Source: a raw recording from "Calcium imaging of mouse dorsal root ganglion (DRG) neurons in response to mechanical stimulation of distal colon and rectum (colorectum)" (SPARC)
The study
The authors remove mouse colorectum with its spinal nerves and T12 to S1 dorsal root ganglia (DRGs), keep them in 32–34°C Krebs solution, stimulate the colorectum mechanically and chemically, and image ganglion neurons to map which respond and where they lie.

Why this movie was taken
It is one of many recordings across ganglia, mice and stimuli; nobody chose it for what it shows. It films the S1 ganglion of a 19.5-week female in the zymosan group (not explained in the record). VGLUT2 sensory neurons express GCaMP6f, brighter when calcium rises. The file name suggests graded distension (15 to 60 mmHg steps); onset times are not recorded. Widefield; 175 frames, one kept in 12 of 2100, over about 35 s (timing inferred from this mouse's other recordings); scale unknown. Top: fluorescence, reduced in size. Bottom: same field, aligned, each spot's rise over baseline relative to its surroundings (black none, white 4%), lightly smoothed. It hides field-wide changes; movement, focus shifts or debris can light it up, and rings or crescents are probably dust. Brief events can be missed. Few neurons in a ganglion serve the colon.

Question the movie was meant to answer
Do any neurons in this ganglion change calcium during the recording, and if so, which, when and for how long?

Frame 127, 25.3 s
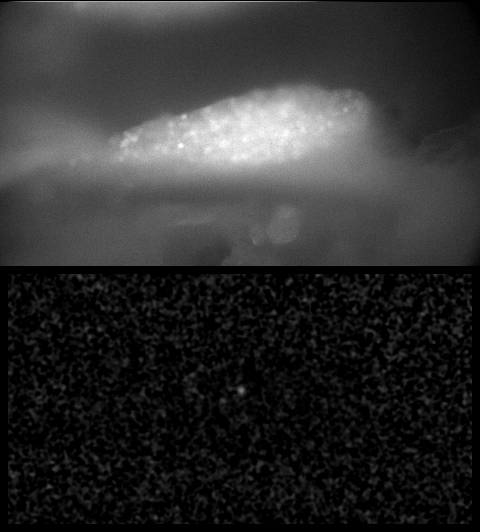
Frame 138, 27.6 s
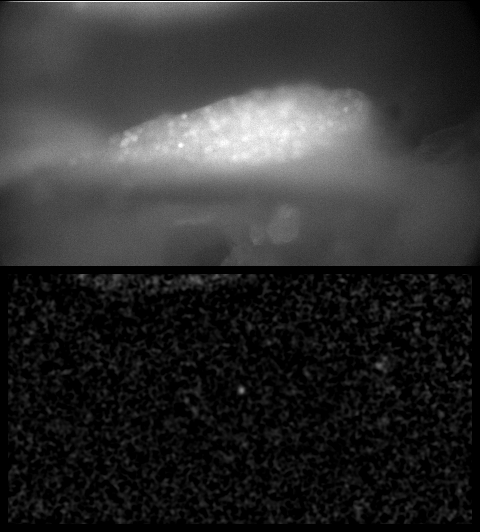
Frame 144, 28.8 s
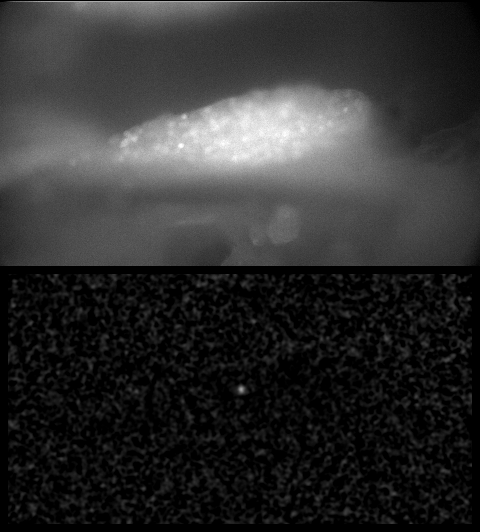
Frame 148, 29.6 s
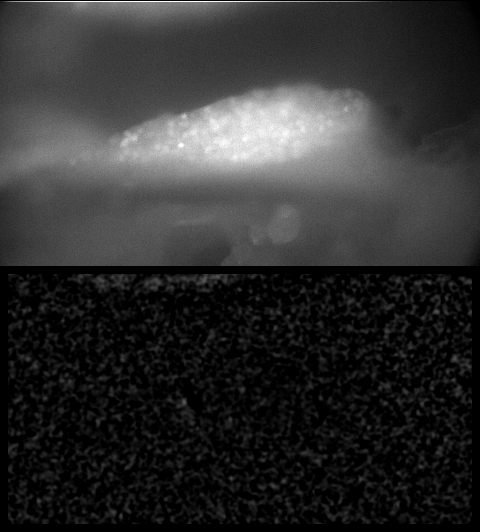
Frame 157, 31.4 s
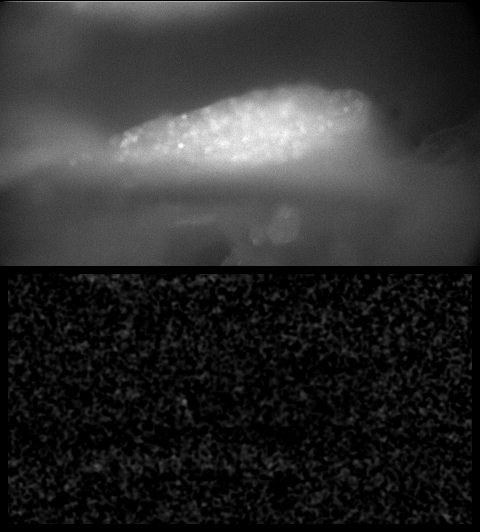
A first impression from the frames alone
One neuron fires two sustained bouts with rebounds, while no neighbour clearly joins. Frames: a round, soma-sized, fixed spot appears at 25.3 s, peaks at about 26 s near the top of the 4% scale, falls to about a third, rebounds from 27.8 s and fades by 29.6 s. It flashes near 30.0-30.6 s and has a second bout at 31.6-34.6 s with its own rebound at 33.8 s. Known: GCaMP6f transients in such somata decay over about a second, so 3-4 s plateaus with rebounds need renewed spikes. Inference: this is phasic discharge in one afferent, not steady slowly adapting firing. The clearance also differs. The level is gone about 0.6 s after 29.0 s, but is only partly lost over 1.3 s after 26.1 s, which suggests spikes continued through the first decline and stopped at the second.

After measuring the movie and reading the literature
One sensory neuron fires irregularly in two recordings
In a mouse ganglion wired to the gut, one nerve cell lit up in two separate bouts with a brief flash between them during a gut-stretch recording, and the same cell was active in one of three other recordings of that ganglion; what drove it is untested and a special 'phasic' firing type is not shown.

What cannot be tested comes first. No spikes were recorded, stimulus times are missing, and only one frame in twelve was available. Cause and spike pattern are therefore open. Two tests the first reading needs came out badly: the rebounds inside each bout are not beyond what unrelated pixels show (7.9, 83 and 9.7% of far pixels have an equal rise somewhere in 25-35 s), and the clearance difference (1.10 against 0.53 s) has overlapping intervals.

The core observation stands, for one soma. In the fluorescence panel, after registration and surround subtraction, a compact spot jumps from noise to 2.2% between 25.1 and 25.3 s, peaks at 4.8%, falls to 0.2% at 29.8 s, flashes at 30.0-30.6 s and rises again from 31.8 to 34.8 s. None of 15,287 far pixels matches the second rise and 0.34% match the flash. Position and width are stable. Residual motion is near-flat. From 31.2 s the field dims, by about 5% over the ganglion, so bout 2 is a relative rise. No neighbour clearly joins; the streak to the left is probably moving structure.

The first reader missed weak activity at 3-9 s: its best three-frame value, 1.65%, exceeds every far pixel (1.28%), though most single bumps cannot be separated from noise. The soma is also active in 1 of 3 other movies of this ganglion, the shear movie of the same layer, from 12.9 to about 22 s, already 4.09% before that movie dims, against 0.41% elsewhere. It is silent in both Lyr1 movies, perhaps because the focus differs. The two-bout pattern itself repeats in none.

The best reading is renewed, irregular spiking in one sensory neuron. The lab's single-spike transients last about 1.3 s, shorter than these bouts. 'Phasic, not slowly adapting' is not supported: the same cell holds an 8-9 s elevation in the shear movie.

The drive is untested. Motion edges near 6, 12.5 and 18.9 s project a step at about 25.3 s, bout 1's onset, in line with steps in a sister movie. But this is post hoc, other edges exist, no displacement occurs at 25.3 s, and the early activity does not fit. Ongoing firing is at least as likely.

The nearest paper, PMC7991386, reports fused responses of this kind with the same method. An earlier study found few colorectal cells in S1 and none there serving both stretch and shear. What remains new is one further example, active in two recordings: a lead, not a finding.

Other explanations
(1) Ongoing irregular firing, spontaneous or contraction-driven, about 45%. For: weak early activity, raised signal at frame 1 of the shear movie, irregular timing. Against: no stimulus-free recording; silent in 2 of 3 other movies (possibly focal plane). (2) Response to a fourth (60 mmHg) step plus after-discharge, about 30%. For: Lyr1_3d tissue steps near 10.7, 17.5, 23.7, 30.4 s; main-movie motion edges near 6.0, 12.5, 18.9 s project to about 25.3 s, bout 1's onset. Against: no displacement at 25.3 s; post hoc projection from one soma; main movie has other edges (2.2, 3.8, 4.6, 10.7, 13.3, 17.3, 23.7 s and more); early activity does not fit. (3) Two step responses, 25.3 and 31.8 s apart by about one step period, about 18%. Against: too many steps if the earlier edges are steps. (4) Motion, focus or dust as the whole signal, under 5%: motion near-flat, fixed footprint, no neighbours; slight blur does grow after about 27 s. (5) Field dimming creating bout 2, under 5%: soma and surround have near-equal resting brightness (ratio 1.02) and no far pixel matches, but dimming does make spurious contrast of 1.9-2.5% at several places in the shear movie.

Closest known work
Nearest: PMC7991386 (opened): same method, tissue and stimuli, fused multi-spike GCaMP6f rises in colorectal DRG somata; differs in cohort and in not describing separate bouts in the parts read. Left as new: only one more example, in an S1 soma of a zymosan-group female, with activity in two recordings. PMC6513768 (opened, passages): 791 colorectal neurons, S1 8.3%, no muscular-mucosal cells in S1. PMC3791392 (opened, passages): maintained discharge in rectal afferent endings during held stretch; endings, not somata. PMC11017743 (opened, passages): spontaneous DRG calcium activity in inflamed mice, lidocaine-tested; L4, in vivo.

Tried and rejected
Went against the reading: within-bout rebounds not beyond what far pixels show; clearance difference not significant; no displacement at bout 1's onset; no activity in 2 Lyr1 movies; two late shear-movie bumps not above far pixels. Silence in Lyr1 not used as a negative: local texture at the soma correlates 0.95 with main, against 0.996 for the same layer. Whole-ganglion search: no convincing co-active cell in the main movie; it finds this soma in 2 movies and candidates in 2 other mice, so it can detect. A 2% rise at (133,278) in Lyr1_4s_S coincides with dimming and was not resolved. Could the processing have made it? The aligned contrast panel, no: the fluorescence panel shows it independently. Temporal smoothing, no: my trace is unsmoothed in time. Keeping 1 frame in 12 cannot invent bouts lasting many frames but hides single spikes and makes rebound shape unreliable; surround subtraction makes bout 2 relative; widefield blur may mix cells at other depths. Spike counting not possible at 5 frames/s. The movie ends at 35 s, so bout 2's end is only just seen.

